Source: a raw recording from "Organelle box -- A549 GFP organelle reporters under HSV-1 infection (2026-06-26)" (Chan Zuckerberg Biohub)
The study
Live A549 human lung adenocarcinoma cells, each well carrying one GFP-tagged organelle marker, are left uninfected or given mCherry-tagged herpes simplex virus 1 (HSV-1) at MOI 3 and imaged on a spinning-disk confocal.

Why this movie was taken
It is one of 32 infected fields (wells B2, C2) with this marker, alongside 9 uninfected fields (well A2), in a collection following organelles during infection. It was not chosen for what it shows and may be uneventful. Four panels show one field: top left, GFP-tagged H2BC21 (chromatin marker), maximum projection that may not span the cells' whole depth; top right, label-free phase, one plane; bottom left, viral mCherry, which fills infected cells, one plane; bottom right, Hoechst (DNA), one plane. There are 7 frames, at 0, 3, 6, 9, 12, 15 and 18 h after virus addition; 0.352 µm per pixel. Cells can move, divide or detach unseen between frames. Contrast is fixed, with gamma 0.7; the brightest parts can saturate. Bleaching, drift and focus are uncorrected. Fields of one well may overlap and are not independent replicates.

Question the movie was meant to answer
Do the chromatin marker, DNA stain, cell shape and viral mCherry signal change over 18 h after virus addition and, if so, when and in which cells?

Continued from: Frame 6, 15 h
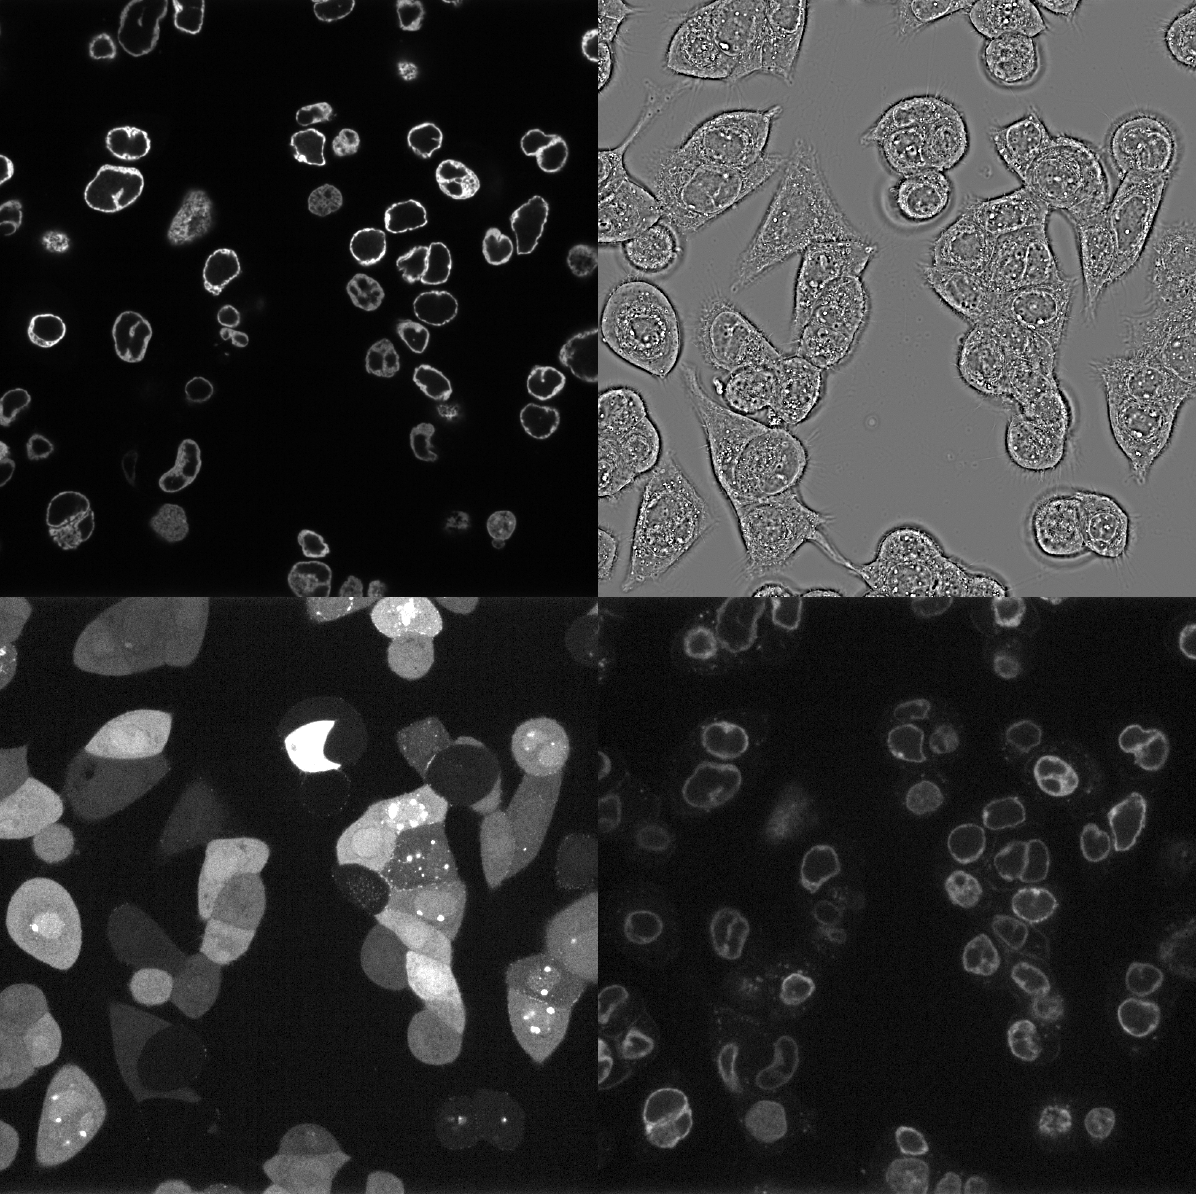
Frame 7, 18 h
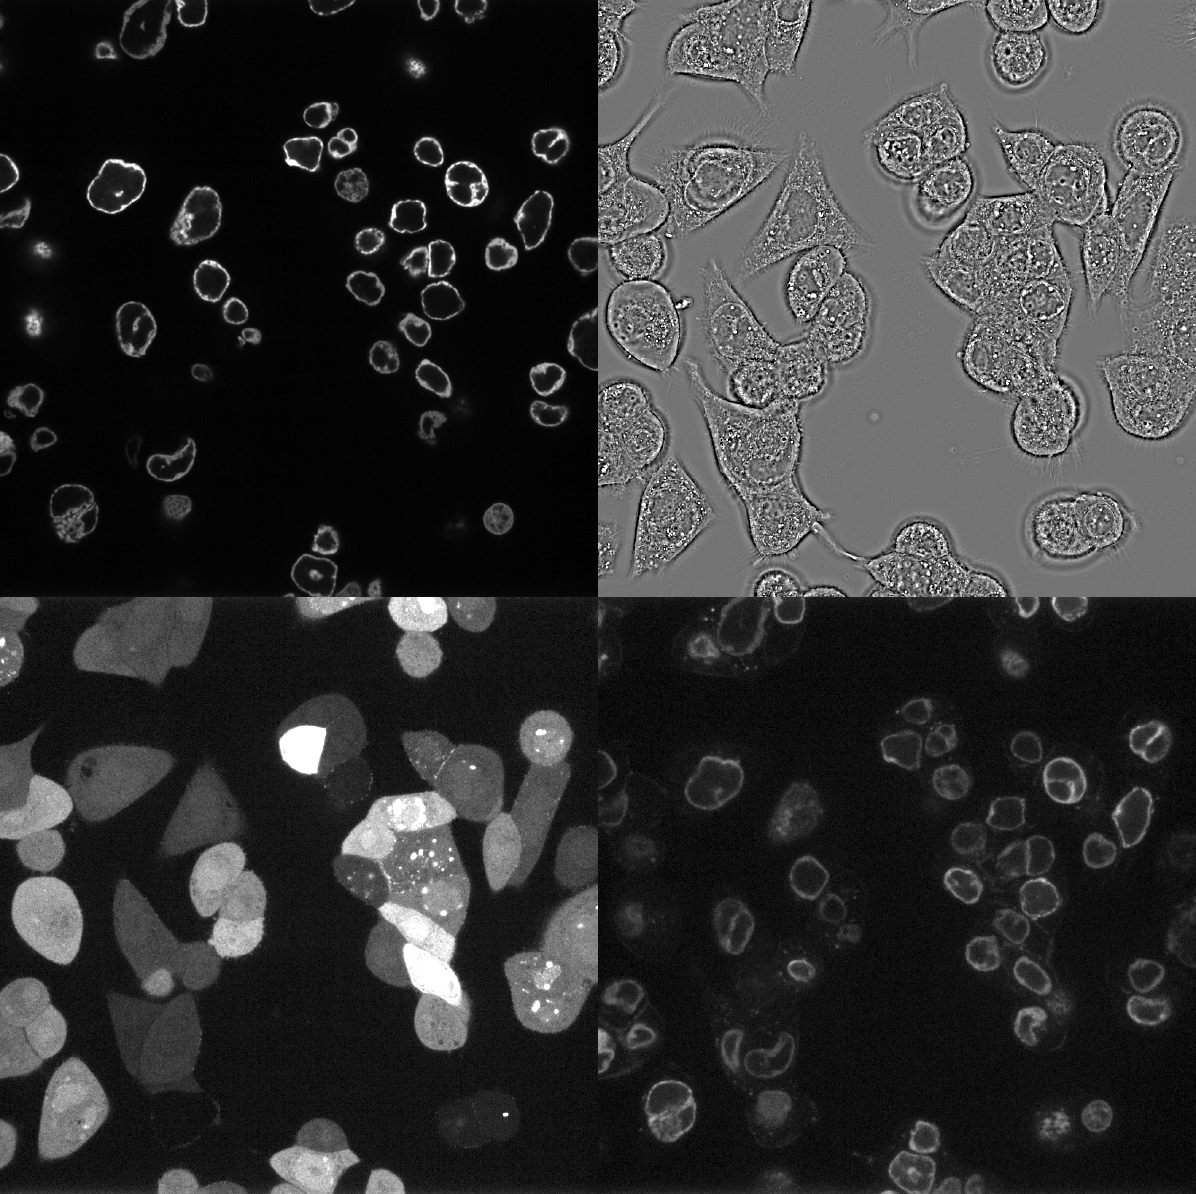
Most of the remaining laggards now express viral genes, several after their nuclei had opened. The bright-Hoechst cell and the bean-nucleus cell, nearly mCherry-dark at 15 h, are clearly positive, supporting late infection. The bright-Hoechst nucleus now has a chromatin bar between large cavities. The large flat cell's filled nucleus has hollowed, leaving residual chromatin at one side, as its mCherry rises. In the puncta-speckled cluster cell, diffuse mCherry rises and the fine specks give way to fewer, larger ones.

Two neighbouring pairs, in the cluster and beside it, no longer show the mCherry step that marked their shared border. Their cytoplasm has probably mixed by fusion, which HSV-1 glycoproteins can drive, though overlap in one plane could mimic this.

One bright infected cell has disappeared beside its hollow-nucleus neighbour, probably by detaching. The large granular cell's H2B shell is now a small, blurred clump with diffuse Hoechst. Its nucleus blurred the same way at 3 h and then reappeared, so defocus is more likely than collapse. A few dark or weakly positive cells keep filled nuclei, so infection remains incomplete.

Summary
HSV-1 turns the host nucleus into a site of viral DNA production, and the displacement of chromatin in these A549 cells fits growing replication compartments, which push H2B into a layer at the nuclear edge in other cells (PMC6832731). At 0 h the cells are mostly flat, their nuclei are filled apart from nucleolus-sized holes, and none shows mCherry. By 3 h several cells retract, some nuclei hold large voids and mCherry is just detectable in a few cells. By 6 h mCherry is clear in about a quarter of cells, including cells with hollow nuclei. By 9 h viral expression is widespread, and H2BC21-GFP and Hoechst form matching shells in many nuclei. From 12 to 15 h lagging nuclei open; in one, separate voids give way to a single cavity, probably by merging, as known for HSV-1 compartments (PMC6546242). By 18 h most laggards express mCherry, and some neighbours may have fused. The staggered onset probably reflects differences in dose, entry or cell state, and onset spreads over more than 3 h even in deliberately synchronised infection (PMC5671993); spread from neighbours is possible. A few nuclei stay filled to the end, while some infected cells re-spread.

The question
Yes, the chromatin marker, DNA pattern, cell shape and mCherry all change. Chromatin voids and cell retraction appear in some cells by 3 h; mCherry is barely detectable then, clear at 6 h and widespread at 9 h. Hoechst largely follows H2B into the nuclear rim, clearly from 6 to 9 h; its overall dimming also occurs in uninfected fields, so it is not evidence of infection. Laggards change at 12 to 18 h. Cell-covered area falls from about 90% to 58%, and the two other infected fields examined also retract from 3 h. In three uninfected fields cover rises, cells keep dividing, nuclei stay filled and mCherry stays absent, so early retraction is probably due to infection, though all three come from one well. Shape is still the weakest guide in a single cell, since flat cells can have hollow nuclei and rounded cells filled ones. Three-hour gaps limit timing and tracking.

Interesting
1. Chromatin clearing and mCherry are uncoupled. At 15 h the bean-shaped nucleus had largely cleared in a nearly mCherry-dark cell, while a large flat cell with several times more mCherry kept a filled nucleus. Reporter expression may lag or depend on cell state. Confidence is high in the mismatch, low in its cause. Test with ICP8 staining and a viral polymerase inhibitor in tracked cells.

2. Neighbours may fuse late. Two pairs lost their mCherry step between 15 and 18 h, suggesting mixed cytoplasm. Confidence is low to moderate, because overlap could mimic it. Test with two differently labelled cell populations, faster z-stacks and gB- or gD-deficient virus.

3. Cavities may resist merging. The bright-Hoechst nucleus keeps a chromatin bar between cavities at 18 h, while another nucleus formed a single cavity by 15 h. Tethered chromatin could separate compartments, or the bar may be a transient stage. Confidence is moderate in the bar, low in its meaning. Test with ICP8, lamin and viral-DNA labelling in frequent 3D imaging.

